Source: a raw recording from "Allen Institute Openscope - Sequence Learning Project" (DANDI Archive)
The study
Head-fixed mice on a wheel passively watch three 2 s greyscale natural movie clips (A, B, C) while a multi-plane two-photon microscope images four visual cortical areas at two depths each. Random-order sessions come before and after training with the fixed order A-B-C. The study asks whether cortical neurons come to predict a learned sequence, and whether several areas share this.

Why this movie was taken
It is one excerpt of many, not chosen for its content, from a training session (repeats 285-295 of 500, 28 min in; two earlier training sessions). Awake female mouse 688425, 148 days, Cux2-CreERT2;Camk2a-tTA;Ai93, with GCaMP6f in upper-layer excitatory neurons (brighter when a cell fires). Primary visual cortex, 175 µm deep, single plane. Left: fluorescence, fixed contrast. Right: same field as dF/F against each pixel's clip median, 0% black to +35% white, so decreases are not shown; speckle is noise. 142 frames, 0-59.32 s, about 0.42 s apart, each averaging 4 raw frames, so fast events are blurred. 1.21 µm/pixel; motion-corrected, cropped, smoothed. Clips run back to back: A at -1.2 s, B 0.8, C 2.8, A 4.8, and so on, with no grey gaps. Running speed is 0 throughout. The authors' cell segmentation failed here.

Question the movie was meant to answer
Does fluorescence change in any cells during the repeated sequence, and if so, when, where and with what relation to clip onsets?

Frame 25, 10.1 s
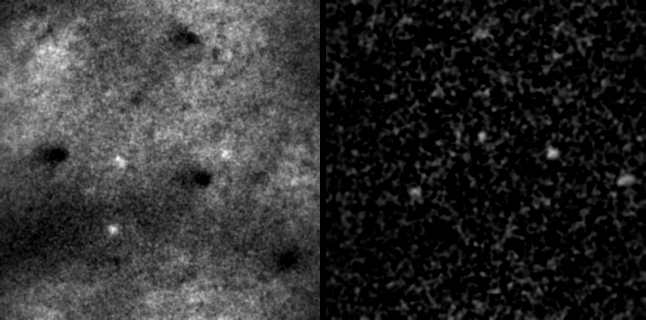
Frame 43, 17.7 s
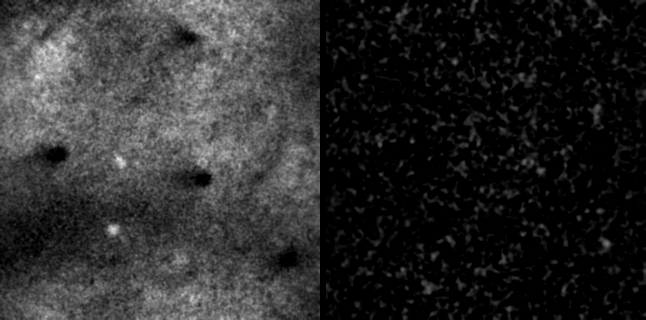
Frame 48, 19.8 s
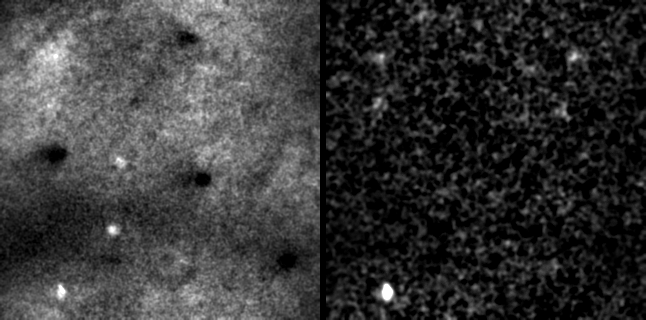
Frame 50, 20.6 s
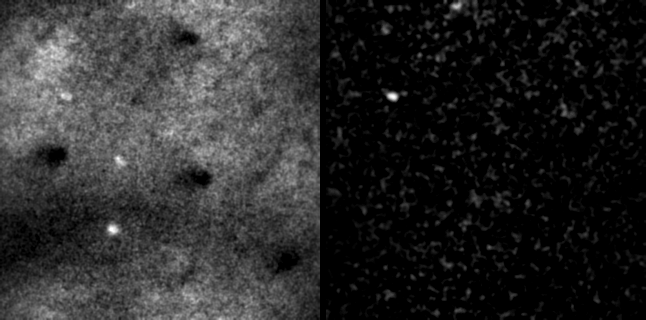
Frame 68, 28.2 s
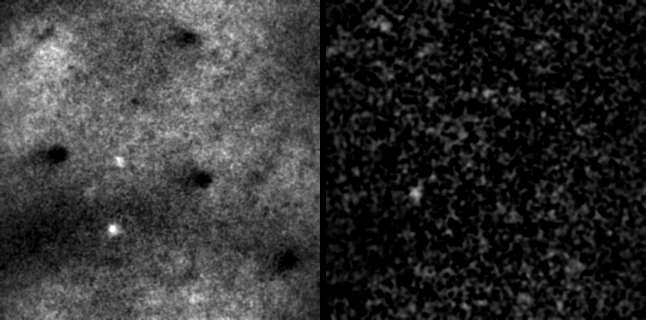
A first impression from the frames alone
Late-C cell and C-to-A pair may share a slow gate: every late-C firing was followed by C-to-A firing, and both stopped for three cycles and returned together. By the notes and sheets, the late-C cell fired at about 10.1-10.5, 28.2-28.6, 34.5 and 58.5 s. Each time the C-to-A cell followed within about 0.8 s (10.9, 29.0, 34.9, 58.9 s). Around 40.8, 46.9 and 52.9 s both were silent, then both came back in the last cycle. The reverse does not hold: the C-to-A cell also fired at 16.8 and 22.7 s without a noted late-C event. Late-C glow looks related too: it is low at 40.4 and 52.2 s before misses and high at 28.2 and 58.1-58.5 s before successes. The dark frame at 21.9 s before a success is a counterexample. If real, these cells share a gain or state variable, or one step of the chain helps to trigger the next, so failures are not independent cell by cell. A shared eye-position change is the simplest rival. With ten cycles and 6-7 C-to-A successes, four of four could arise by chance roughly 7-17% of the time.

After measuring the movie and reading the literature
Cells tuned to one movie moment fail together
In mouse visual cortex, two cells that fire near the end of a repeated clip did come and go together over ten repeats, but all seven cells found to be tuned to that moment missed the same two repeats while cells tuned to other moments kept firing, so a cause shared by the group fits better than one cell triggering the next; what the cause is was not tested.

A mouse watched three clips over and over while upper-layer cells of primary visual cortex were imaged. The first reader saw that one late-C cell was always followed by a cell firing at the change to A, and that both fell silent and returned together.

What could not be tested comes first: eye position is not in the files, and each session gives about ten cycles. The cause is therefore open.

The firing is real. The late-C cell fires in 4 of 10 cycles and the C-to-A cell follows in 4 of 4; 2 of its 6 strong events come without the late-C cell. Its silence covers two cycles, not three. Amplitudes correlate over cycles (r=0.74, p=0.006). Such one-way patterns occur in 10 of 75 pairs, with 4.5 expected, so this one alone proves little.

The pair belongs to a group. Seven phase-locked cells share this moment, and 7 of 7 miss at 46.9 and 52.9 s, which shuffling gives in 0.7%. Between those misses, 3 of 4 late-B and 4 of 6 early-C cells fire, so a field-wide slow gate fails. Over 21 phase-locked cells, 41 of 47 pairs tuned within 0.6 s of each other co-vary positively (mean r=0.35, p=0.003), also with the late group left out (0.30). At 0.6-2 s it is about zero, with an unexplained 0.12 at 2-3 s.

Three results limit this. Without the two silent cycles the late group no longer co-varies (r=0.06, p=0.21): its shared failure is one run of two missed cycles, and a slow state limited to this group, such as a sustained gaze offset, remains possible. With the seven removed, the other cells show no dip at those moments. At day 145 in the same mouse co-variation is not significant (0.08, p=0.07), while AM of a second mouse shows it in 14 pairs (0.38, p=0.003).

A trigger is unlikely: at day 145, 0 of 3 late-C events were followed, though the follower may be out of plane, and before training the follower fired without it.

Could processing produce it? Averaging four frames blurs the order within about 0.4 s, and the one-minute excerpt limits everything to ten cycles. Neither makes distant cells fail together: pairs over 80 px apart still give 0.34, off-cell points give 0.01, and motion and focus checks are clean. Depth shifts were checked only through image similarity.

The nearest paper opened, PMC8397750, describes shared movie episodes with gain changing over trials and weeks. This is a small example of that kind. All 500 repeats with gaze would decide the cause.

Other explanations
(1) Slow gate. As a field-wide state: against it, other groups fire at 49.6-51.7 s between the silent cycles, running is 0. As a slow state limited to the late group, such as a sustained gaze offset for 6-12 s: for it, the group's co-variation is all in the two adjacent silent cycles; it is the first reader's idea in narrowed form and cannot be excluded. 0.22 (nearly all for the limited form). (2) Chain, late-C helping to trigger C-to-A: for, order 4 of 4, and partial r=0.96 given the other late cells against 0.54-0.75 for five others, and pair r=0.67 without the silent cycles; but n=8-10 and post hoc. Against, 2 of 6 strong C-to-A events lack it; 0 of 3 followed at day 145 (weak, plane); day 142 event around a C-to-A change without the late-C cell. 0.05. (3) Coincidence of independent cells: four-of-four 7-33% by chance, but group tests 0.3-0.7%. 0.09. (4) Motion, focus, contamination: negative. 0.04.

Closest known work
Nearest, opened in passages: PMC8397750 (Nat Commun 2021). Mouse V1 responses to repeated movies are sparse, precisely timed, stochastic 'episodes'; tensor components (neuron x movie time x trial) show episodes shared across neurons with gain varying over trials and weeks. Same: fixed timing, moment-specific gain shared by groups. Different: emphasis on weeks; I saw no test of pairwise failure within a minute; it leaves behavioural causes open. Left as new: only this small example in a fixed clip sequence. PMC4534383, opened in passages: shared multiplicative gain gives correlations among similarly tuned cells because it scales driven cells; different stimuli, not movie moments. Abstracts only, not opened: PMC13738441 (marmoset V1, fixational eye movements explain nearly all shared variability); PMC10506534 and PMC9534749 (saccades and mouse visual cortex); PMC10849505 (sequence timing in V1).

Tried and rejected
Field-wide slow gate: rejected by firing of 3 of 4 late-B and 4 of 6 early-C cells between the silent cycles. But the early-C group is also low at 45 s (1 of 6) and the late group also at 4.6 and 40.6 s (1 of 7 each). Independent of phase-locking, cells above 4 SD at the C-A change number 1-2 of 59 at 40.9, 46.9 and 52.9 s against 5-9 in the other seven; with the seven late cells removed no dip remains (1, 1, 2 against 0-5), so the failure is not shown beyond those seven. Late group without silent cycles: r=0.06, p=0.21. Late-C cell against the mean of the other late cells: r only 0.42; C-to-A cell 0.91. Partial r=0.96: not used, n=10 and post hoc. Late-C glow as a predictor: inconclusive. Registration script failed once, redone.

